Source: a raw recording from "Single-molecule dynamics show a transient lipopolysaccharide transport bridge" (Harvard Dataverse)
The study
The authors film bacteria (inferred to be live Escherichia coli) with one subunit of the LPS transport machine (LptA, B, C, D or E) dye-labelled. By general knowledge, this machine carries LPS from the inner to the outer membrane. Some recordings are for tracking, others for spot lifetimes, in untreated or altered cells.

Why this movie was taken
It is one of several lifetime recordings of labelled LptB, the cytoplasmic ATPase of the inner-membrane complex, in untreated cells. Grey is LptB fluorescence; tag and exact dye are unknown, and cell outlines are not shown. TIRF lights only the side of each cell next to the coverslip. There are 150 frames, 0.50 s apart (500 ms exposure), 0 to 74.8 s, the start of a 200 s recording; no stimulus is recorded. The view is a spot-rich 30.7 µm square, 0.080 µm per pixel after 2x enlargement, lightly smoothed, with one static background subtracted and fixed contrast; the brightest objects saturate. Bleaching and drift are not corrected. Spots may also vanish by bleaching, blinking or leaving the lit zone, and some may be dye stuck to the glass.

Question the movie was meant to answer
How long do individual LptB spots remain visible, and how do they behave over that time?

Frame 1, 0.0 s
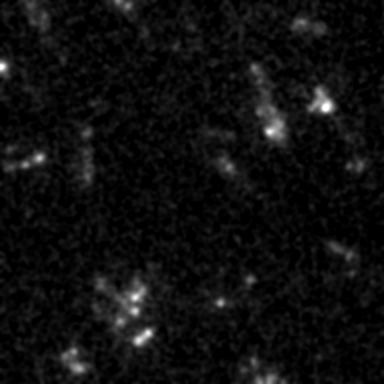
LptB is the ATPase that powers LPS export. In well-studied E. coli, two copies sit on the cytoplasmic face of the inner membrane beneath LptF and LptG, and their ATP cycle drives LPS out of that membrane, through LptC and along a periplasmic bridge of LptA to LptD and LptE in the outer membrane. A complex joined to such a bridge should be held nearly in place, because outer-membrane proteins barely diffuse, whereas an unbridged complex could wander in the inner membrane. The 500 ms exposure helps separate these cases: a confined LptB builds up a compact spot, while a mobile one smears into haze. How long each spot lasts can then report on how long LptB stays confined, with bleaching setting an upper limit.

At the start, labelled LptB shows both appearances. Compact spots stand out within dimmer, elongated patches a few micrometres long, probably the lit undersides of single or adjoining rods, so the haze may be mobile or out-of-focus LptB. The brightest foci, such as the saturated one in the close-up, probably hold several dyes. Isolated round spots with no surrounding haze could be sparsely labelled cells or dye on the glass. One frame cannot show which LptB is held or bridged.

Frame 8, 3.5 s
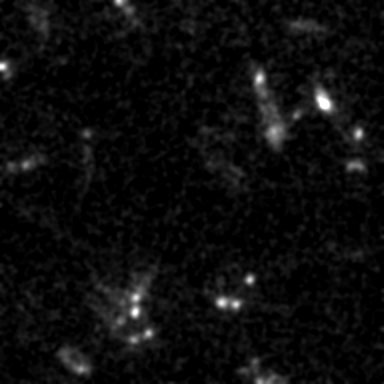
LptB now separates into two behaviours, molecules that stay put for seconds and molecules that roam or pause only briefly. In the tallest hazy rod, LptB forms a compact spot at mid-length that holds from 0.5 to 2.0 s and is gone by 2.5 s, while another focus appears nearer one end and fluctuates. The surrounding haze stays within the same rod-shaped outline, which favours mobile LptB in the inner membrane over out-of-focus light. The short-lived spot may be a complex that docked briefly on a bridge and let go, but slowed diffusion or dye loss would look the same.

Two neighbouring foci in the lower-left cluster keep their positions throughout, as expected for bridged complexes. In a separate, dim short rod, a second spot appears by 1.0 s about 1.1 µm from the first and stays; it could be newly captured LptB or dye recovering from a dark state. The brightest focus gains signal and changes shape, so it probably contains several LptB molecules, some of them moving.

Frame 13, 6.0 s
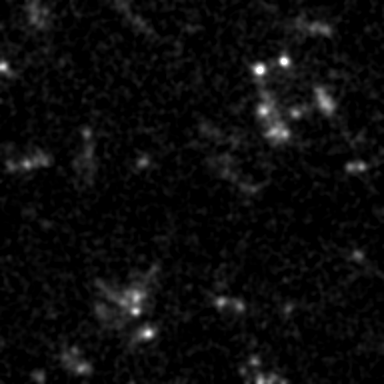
LptB keeps exchanging between confined and mobile states, but some of these on-off changes may be dye photophysics. In the tallest rod, the focus near one end loosens into haze by 4.5 to 5.0 s, then LptB is compact again from 5.5 s, about 0.6 µm closer to the pole than at 3.5 s. This could be one complex released and held again, or a second molecule captured there. New foci also form at 6.0 s, one along the rod and one just beside its lower end.

Just beside that pole, a spot is bright at 4.5 s, almost gone at 5.0 to 5.5 s, and bright again at 6.0 s in the same place. Such exact return favours blinking of a fixed dye over fresh binding, so a disappearance need not mean release.

The brightest focus fades over about 2 s into a dim elongated patch, consistent with several LptB molecules bleaching or dispersing. The lower focus of the lower-left pair still holds, whereas the upper one becomes more diffuse, weakening the idea that both are stably bridged.

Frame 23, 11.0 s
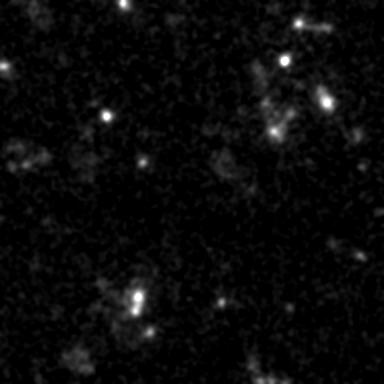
LptB is still split between brief confinement and long-held positions, often within one cell. In the tall rod, the spot at the pole is gone by 7.0 s while haze persists along the rod, so that LptB was released or its dye went dark. The mid-rod focus dissolves into a continuous streak by 9.5 s, as expected for mobile LptB. Beside the rod's lower end, LptB brightens at 6.5 s and is gone by 7.0 s, a pause of only about a second.

In the short patch, LptB condenses by 7.0 s, sits about 0.7 µm toward the other end at 9.5 s, smears at 10.0 s and is compact again at 11.0 s. This suggests LptB moving and pausing within one cell, although alternating molecules could look similar. If this is where the brightest focus faded, its recovery argues against bleaching alone.

The upper lower-left focus sharpens again in place, reviving a stable site for that pair. The spot beside the tall rod's pole stays lit. New foci at the top hold from about 7 s, consistent with bridge capture; an isolated one lit from 10.5 s, with no haze around it, could be glass-bound dye.

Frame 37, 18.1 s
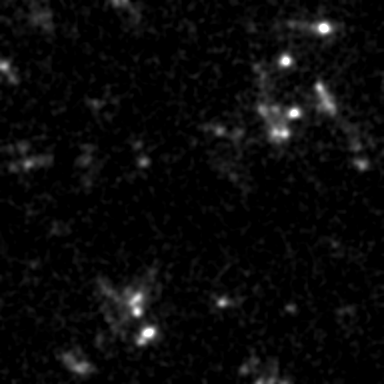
LptB is being held at new sites while other sites let go, so confinement here typically lasts seconds. Beside the tall rod's lower end, LptB is only faint at 11.0 s, missing at 12.0 s, diffuse at 13.6 s, then compact and fixed from 14.1 to 18.1 s. That sequence fits a mobile complex being captured, perhaps on an LptA bridge, though the bridge itself is unseen. A second focus lies about 0.6 µm away at 16.1 s and is gone by 16.6 s, so other LptB passes close by without settling.

In the thin rod near the top, LptB is held near one end through 16.1 s, when a second focus is already bright about 2 µm away; by 17.1 s only the second remains. The two overlap in time, so one molecule was newly held as another let go or went dark, and a single fast crossing is ruled out. The other top focus is gone by 13.6 s, so any bridging of these two was temporary.

An isolated spot steady through 17.6 s is gone by 18.1 s, fitting single-step bleaching or release. The short patch relaxes from a focus into a streak, as if LptB were freed, while the spot by the tall rod's pole persists.

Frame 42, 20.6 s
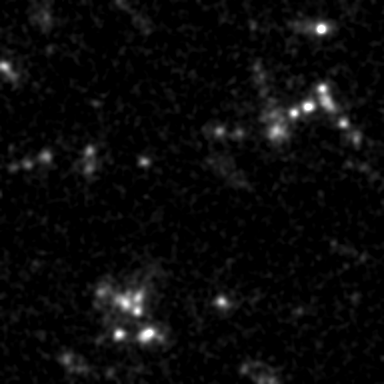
LptB is being captured at new positions while older sites let go, and one cell shows the step from mobile to held. Next to the spot fixed beside the tall rod's lower end since 14.1 s, LptB is a faint streak at 19.6 s, a blur at 20.1 s and a compact focus at 20.6 s, about 1.2 µm away. The first spot remains, so a second molecule probably slowed there, perhaps by joining an LptA bridge.

In the thin top rod, the focus dissolves into haze at 18.6 to 19.6 s, then is compact again by 20.1 s near the same end. Release and recapture fit, though blinking over a mobile background could look similar.

Other changes are more ambiguous. The isolated spot near the tall rod's upper end dims at 18.6 s and is gone by 19.1 s without visible spreading, as in bleaching or fast release. In the lower-left cluster, a fixed spot appears abruptly at 19.1 s and stays, through capture or dye recovery.

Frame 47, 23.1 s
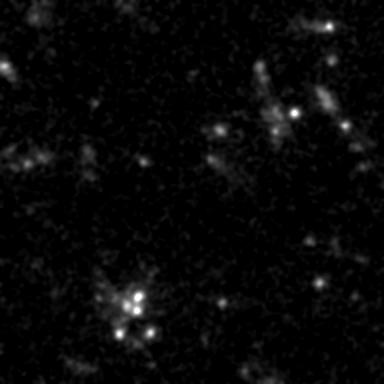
LptB is being released as well as captured, and this interval shows one release in progress. Of the two foci beside the tall rod's lower end, the outer one stays compact through 21.6 s, stretches into a dim streak toward the short patch at 22.1 s and is gone by 22.6 s. The patch's own end focus loosens at the same time into haze that persists. Smearing before loss favours LptB becoming mobile, perhaps by leaving a bridge, over simple bleaching, although stray molecules from the patch could have made the streak. The inner focus stays bright and fixed, so letting go is a local event.

In the tall rod, LptB pauses near the upper pole at 21.6 to 22.1 s, then smears, while a lower focus sharpens only at 22.6 s. Such brief stops could be slowed diffusion rather than docking. The thin top rod's focus shifts about 0.6 µm toward the pole, so that LptB is not stably anchored unless molecules swapped.

The lower-left pair holds. A new isolated spot stays from 21.1 s, through capture, dye recovery or glass binding.

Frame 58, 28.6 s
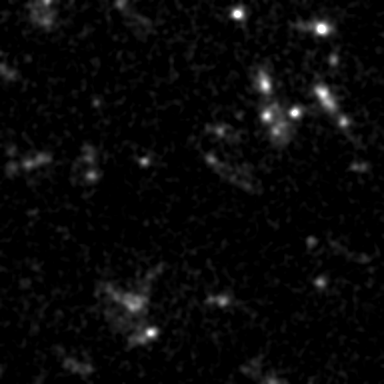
LptB is switching between roaming and holding within single cells. In the tall rod, LptB pauses near the pole at 23.6 s, then is mostly haze from 24.1 to 27.6 s, apart from a weak lower focus that has kept its place since about 3.5 s; by 28.6 s two bright foci have formed, one in the upper half and one lower down. Two molecules probably slowed or docked within a second, although dye recovery or a brief pause remains possible.

In the thin top rod, the focus dissolves into haze at 25.6 to 26.1 s, is compact again by 26.6 s, then creeps about 0.6 µm back along the rod by 28.6 s, so this LptB is slowed but not anchored.

Just beyond the short patch's lower end, LptB leaves its focus by 24.1 s, spreads along a narrow track at 25.1 s, then holds from 26.1 s within about 0.4 µm of the old site. The track favours movement over blinking, but the returning molecule may be different.

In the lower-left cluster, three close foci give way to haze by 28.6 s and one of the two below goes, while its partner persists. Release and bleaching may both contribute. The focus beside the tall rod's lower end has now held for 14 s, as expected for stable bridging, though glass-bound dye could match it. A bright isolated spot appears by 27.1 s, nearly vanishes at 28.1 s and returns in place at 28.6 s, which favours a blinking fixed dye.

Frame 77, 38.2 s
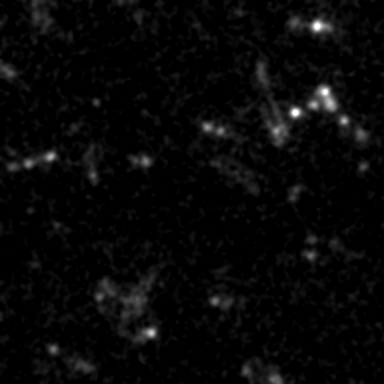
LptB is held for seconds at some sites and for many seconds at others, suggesting more than one kind of confinement. In the tall rod, the mid-cell focus stays in place through 31.6 s, while the upper one moves about 1 µm toward it by 31.6 s and then weakens. Both are lost by 32.6 s, leaving mainly haze and a weak lower focus. The upper LptB probably moved slowly or between pauses instead of being anchored; release or bleaching could have ended either signal.

In the thin top rod, LptB creeps on for another 0.4 µm, then stops near mid-rod at about 31 s and stays fixed to 38.2 s. Creep that ends in a lasting stop fits a slowly moving complex docking at last.

LptB beside the tall rod has now held for about 24 s, and the focus beyond the short patch for about 12 s, as expected for stable bridging. Near the former, another LptB focus appears by 36.6 s and lies about 0.5 µm farther away at 38.2 s, close to the site vacated at 22 s. Repeated movement here makes a cell plausible, though the fixed spot could still be glass-bound dye.

In the lower-left cluster, LptB briefly gathers into several foci, then a new focus at 35.1 to 36.6 s gives way to haze; the lower focus persists. The bright isolated spot from 27.1 s vanishes by 30.1 s without visible spreading, consistent with bleaching or another dark spell.

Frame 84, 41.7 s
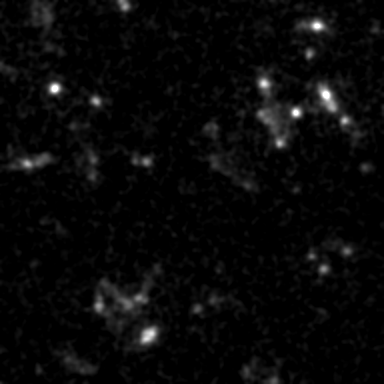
LptB roams between pauses near the fixed spot beside the tall rod, while the fixed spot itself does not move. The mobile LptB, compact at 38.2 s, fades at 38.7 to 39.2 s, reappears at 39.7 s, is closer to the fixed spot at 40.2 s, then blurs back toward the short patch at 41.2 s and is gone by 41.7 s. The fixed LptB, now held nearly 28 s, stays bright throughout, so these are probably separate molecules, one perhaps bridged and the other unbridged. The focus beyond the patch also holds, for nearly 16 s.

In the tall rod, the weak lower focus that had kept its place since about 3.5 s fades by 41.7 s. A second focus is already present beside it at 40.7 s and pauses about 1 µm closer to the pole, so this is another LptB and not the same one moving. Haze in the upper half sharpens into a focus only at 41.7 s, too recently to call capture.

Elsewhere, an isolated spot lasts only from 39.2 to 41.2 s and vanishes without spreading, which could be bleaching, blinking or brief glass binding; another appears abruptly at 38.7 s and stays. The lower focus in the lower-left cluster brightens and elongates at 41.7 s, probably as another LptB arrives.

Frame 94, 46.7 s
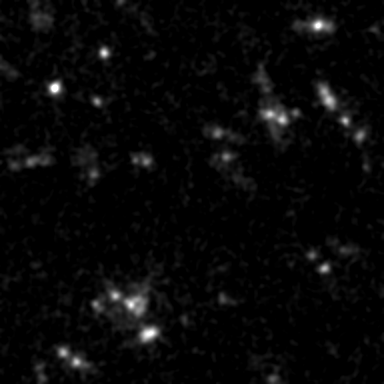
LptB loses most of the confined signal at the site beside the tall rod, followed since 14.1 s. This spot, in place for about 32 s, is still bright at 46.2 s but only a dim focus in the same place at 46.7 s, with no smear. An abrupt partial loss in place is more like bleaching or blinking of one dye among several than release, although a fast departure that left another LptB behind would look similar. Those 32 s are therefore probably a minimum for how long LptB was held.

Before that, a mobile LptB reappears between this spot and the short patch at 42.7 s, comes within about 1 µm of the spot by 43.2 s, is lost at 43.7 s, streaks beside the spot at 44.2 s and is compact near the patch at 46.2 s, without settling.

In the tall rod, both foci dissolve into haze by 42.7 s, so the upper one was only a pause; two foci form mid-rod at 46.7 s. Beyond the patch, LptB still holds after about 20 s, joined since 42.7 s by a second focus farther out, which may be newly captured.

In the lower-left cluster, LptB is confined at one edge from 43.2 to 45.2 s, then disperses or goes dark.

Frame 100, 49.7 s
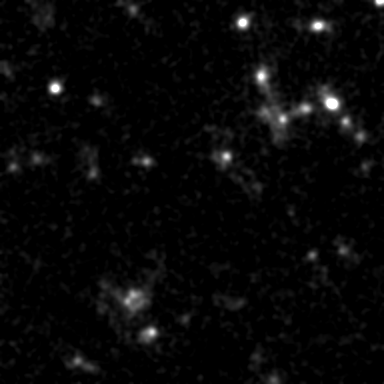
LptB turns from mobile to held at the tall rod's upper end, in about a second. One of its two mid-rod foci is gone by 47.7 s and the other has weakened, so these were mostly pauses. The upper haze then gathers into a blurred blob at 47.7 s and a compact focus from 48.2 s that stays put, probably as a diffusing complex slows or docks.

In the short patch, LptB goes from two foci at 47.2 s to a streak, then a single saturated focus at its lower end by 49.7 s. This suggests several molecules gathering or overlapping. The two foci beyond it hold, the inner for about 23 s.

Beside the tall rod, the dim remnant keeps its place through 48.7 s, as expected if part of the dye there bleached and some LptB is still held. A mobile LptB passes close by, stretching signal toward the patch at 48.2 s and lying compact about 0.9 µm away at 49.7 s.

The persistent lower focus of the lower-left cluster again resolves into two at 49.2 s, supporting more than one LptB there. An isolated spot dims in place and is gone by 48.7 s, consistent with bleaching, while another lights up abruptly at 47.7 s and stays.

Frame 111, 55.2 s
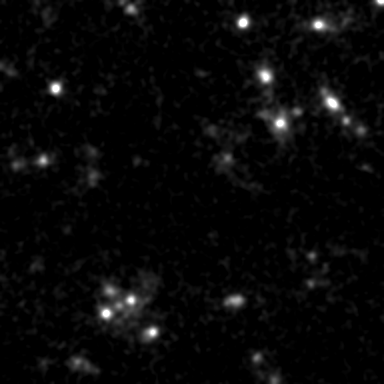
LptB in the lower-left cluster goes from mostly mobile to mostly held within about 3 s. Haze at 50.7 s gives way to a central focus by 51.7 s and several distinct foci by 53.2 s. The central one then stays put, whereas the edge one shifts about 0.7 µm by 54.2 s before holding, so LptB there was not anchored at first unless molecules swapped. Several complexes slowing or docking close together would fit.

In the tall rod, the upper LptB stays confined for about 6 s, then its signal broadens from 53.7 s and by 55.2 s is centred about 0.3 µm farther from the pole. Either it moved or a second LptB is overlapping it. Lower LptB roams as haze until a bright focus forms by 53.7 s, then shifts about 0.4 µm up the rod by 55.2 s.

The short patch's saturated focus spreads into a dim streak by 53.2 to 54.2 s, then partly regathers, favouring dispersal over bleaching. Just beyond it, the inner LptB has held for about 29 s, but the outer is missing from 51.7 s and returns faintly.

The dim signal at the former 32 s site stays in place after the mobile LptB beside it has gone, which again supports partial bleaching there.

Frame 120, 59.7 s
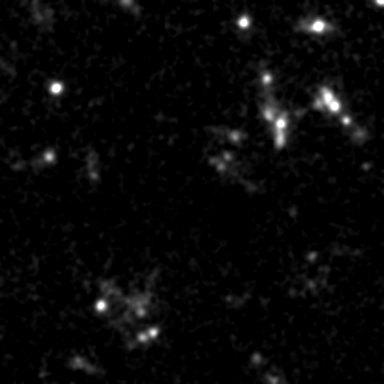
LptB in the lower-left cluster swings back toward mobile. Its central LptB, confined since 51.7 s, spreads into haze by 57.2 s, suggesting that a complex left its site, whereas LptB along one edge gathers until it saturates at 58.2 to 59.2 s. That edge signal is elongated, then shrinks to one compact focus at 59.7 s, so two neighbouring molecules probably overlapped before one left or bleached. The lower focus again resolves into two, about 1 µm apart, reinforcing the case for several LptB there.

In the tall rod, the upper signal divides at 55.7 s. A bright focus now stays about 0.4 µm from the place held at 48 to 54 s, while weaker signal lies toward the pole, is gone by 56.2 s and shows again at 57.2 to 57.7 s. At least two molecules therefore share this end, and the first hold probably lasted only about 6 s before one moved or replaced another. Lower LptB stays in place below mid-rod from 55.2 s, while roaming signal sharpens on either side at 59.7 s. The short patch turns to a streak and regathers, as mobile LptB would.

Just beyond the patch, the inner LptB has now held about 33 s, as long as the bright spot beside the tall rod, favouring a stable bridge over slowed diffusion, though glass-bound dye remains possible.

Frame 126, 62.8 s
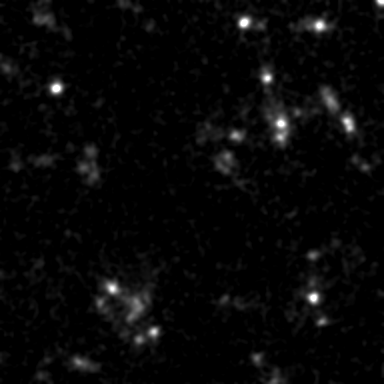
LptB in the short patch goes from held to mobile, while its neighbours stay put. Of two saturated foci there, the lower one dims first, from 60.2 s, and both are lost by 61.2 s. LptB is then haze with a weaker side focus, and by 62.8 s only a dim streak. This looks like several complexes dispersing, although the falling total signal suggests bleaching or exit from the lit zone too.

Just beyond, a second LptB resolves about 0.8 µm from the long-held one at 60.7 s, moves to about 0.5 µm by 61.7 s and stays beside it. It may have come from the outer haze, which fades as the pair brightens. The long-held LptB does not shift, now after about 36 s, as expected for a stable bridge.

In the tall rod, the upper LptB has held at its new place for about 7 s and the lower bright one persists. A flanking streak below it becomes a compact focus from 60.2 s, whereas LptB above pauses, then smears.

In the lower-left cluster, the edge focus dims in place and is gone by 60.7 s, through bleaching or release. A focus 1.6 µm away at 62.8 s is too recent to call capture.

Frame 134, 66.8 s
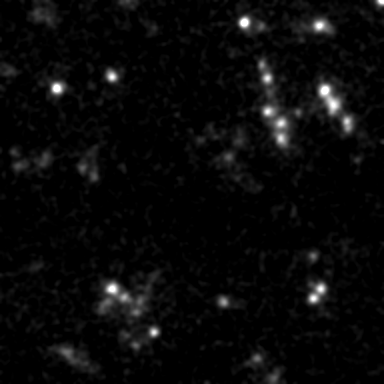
LptB near the tall rod's upper end is approached again by a second molecule, while the first stays held. The held focus elongates at 64.3 s, resolves into two about 0.7 µm apart by 65.3 s, and by 66.8 s the newcomer is fainter and about 1.1 µm away, toward the pole. It probably paused without anchoring, whereas the LptB that settled at 55.7 s has now held for about 11 s. Both lower foci persist, and haze above them becomes compact only at 66.8 s, too recently to call capture.

In the short patch, LptB alternates between focus and streak until two bright foci form at 66.8 s. This recovery weakens my suggestion that bleaching explained its earlier loss; dispersal or exit from the lit zone fits better. The pair beyond it stays put, the longer-held LptB for about 40 s.

In the lower-left cluster, one of the two lower foci is lost by 63.3 s, while its partner and the bright upper focus hold. At lower right, a second focus settles by 65.3 s about 0.9 µm from a spot lit since 62.8 s. An isolated spot also appears at 64.8 s and stays, through capture, dye recovery or glass binding.

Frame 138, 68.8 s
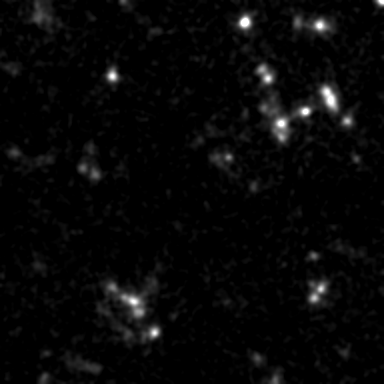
LptB between the tall rod and the short patch goes from mobile to held in about a second. Signal beside the dim remnant becomes a streak at 67.3 s, then a bright focus from 67.8 s that stays put, about 0.6 µm from the remnant. This fits another complex slowing or docking near the former 32 s site. That supports a cell lying there, though a brief pause remains possible.

In the tall rod, the mid-rod focus dissolves into haze by 68.3 s, so it was only a pause. Of the two lower foci, the lower one loosens into haze while the other stays fixed. The upper LptB has held for about 13 s; signal beside it blurs, then gathers again toward the pole at 68.8 s. Beyond the patch, the second of the pair is gone by 67.3 s, while the longer-held LptB stays.

In the lower-left cluster, LptB fades from the upper focus by 67.8 s while an edge focus appears briefly, then central foci brighten; movement is likely, but molecules may have swapped. An isolated spot lit since 38.7 s is bright at 68.3 s and gone by 68.8 s without smearing, as in single-step bleaching of dye held for 30 s, perhaps on the glass.

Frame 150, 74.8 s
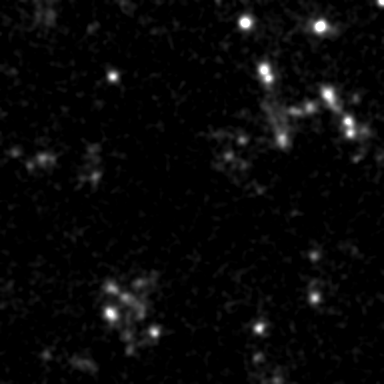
LptB gives up some sites while the longest-held ones last to the end of the clip. In the tall rod, the upper LptB has stayed confined at one place for about 19 s. The signal poleward of it vanishes by 70.8 s and returns as a bright focus by 73.8 s, so a mobile molecule probably paused there again. The brighter lower focus, held about 17 s, is lost by 72.8 s; haze remains, but release and bleaching cannot be separated. In the thin top rod, LptB has not moved from near mid-rod for about 44 s.

Between the tall rod and the short patch, LptB brightens and spreads into a streak by 70.8 s, so the capture I suggested at 68.8 s was a pause. By 72.8 s only dim signal remains, at the former 32 s site, before LptB gathers on either side again from 73.3 s. Just beyond the patch, LptB remains confined, about 48 s if one molecule, although its brightening from 69.3 s suggests that another joined; a second focus lies about 1 µm away at 74.8 s.

In the lower-left cluster, central LptB disperses after 69.8 s as an edge focus gathers. Confinement therefore ranges from about a second to tens of seconds, fitting brief pauses alongside possible bridging; bleaching and the clip's end make long holds minimum estimates.

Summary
LptB is the ATPase that powers LPS extraction from the inner membrane. In other work, its complex passes LPS through LptC onto an LptA bridge leading to LptD/E (PMC9972910), and outer-membrane proteins do not diffuse (PMC11912417). A bridged LptB should be nearly immobile, whereas an unbridged one should roam the inner membrane.

LptB showed both behaviours throughout, often in one rod. In the tall rod it was mostly haze from 24.1 to 27.6 s, then formed two foci by 28.6 s. Beside that rod, LptB slowed from streak to focus at 19.6 to 20.6 s and smeared away at 22.1 s. A nearby signal held brightly from 14.1 to 46.2 s, then dropped in one frame to a dim focus in the same place. Other LptB stopped beyond the short patch from 26.1 s and in the thin top rod from about 31 s, both to the end. Near the tall rod's upper end, one signal held for about 6 s from 48.2 s, then a focus 0.4 µm away held from 55.7 s to the end, while other signal came and went. Lower-left LptB swung between haze and foci several times. Total signal in the rods changed little after the first seconds, so exchange continued without a clear overall trend. It probably reflects capture and release, although bridges were never seen directly.

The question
Partly answered. Most spots were brief: when foci inside rods were linked automatically and traces of at least 1 s counted, about half ended within 2 s, 15 to 20% outlasted 5 s and roughly 5% outlasted 20 s. A second untreated LptB recording gave a similar spread. Brief spots often blurred into streaks, as mobile LptB would (41.2 s, 70.8 s). Long ones stayed in place for about 32 s (14.1 to 46.2 s), and at least 19 s (55.7 to 74.8 s), 44 s (31.1 to 74.8 s), 48 s (26.1 to 74.8 s) and the whole clip (the lower focus of the lower-left cluster), if each was one molecule. A steady shared drift of about 0.4 µm over the clip is stage movement, not LptB. Some isolated spots vanished without smearing (30.1 s, 68.8 s), one after 30 s and one after blinking, so bleaching cannot be separated from release. Crowding, possible glass-bound dye and the clip's end prevent a reliable mean lifetime or a count of distinct bound states.

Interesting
1. LptB signal returns to former sites. Beyond the short patch, an outer focus at 42.7 to 50.7 s is seen again within about 0.2 µm at 70.3 to 71.3 s. In the lower-left cluster, a site lit at 59.7 to 60.2 s is lit again from 68.3 s. Bridges or LptD may outlast individual LptB visits, but dye recovery or chance could explain this. Confidence is low to moderate. Two-colour imaging with LptD, and LptA depletion, would test it.

2. Long-held LptB is not confined to rod ends. It sits near the middle of the thin top rod and more than 1 µm from the tall rod's upper end. This would suit LPS insertion that is spread over the cell, as reported in E. coli (PMC11912417), but only two rods are clear enough to judge. Confidence is low. Cell outlines and many mapped cells would test it.

3. Some LptB shifts slowly before it stops. In the thin top rod it creeps about 1 µm from 26.6 to 31.1 s and then stays fixed; the tall rod's lower focus shifts about 0.4 µm before holding from 55.2 s. Complexes may search slowly before docking, but overlapping molecules could mimic creep. Confidence is low to moderate. Faster imaging at sparser labelling would test it.

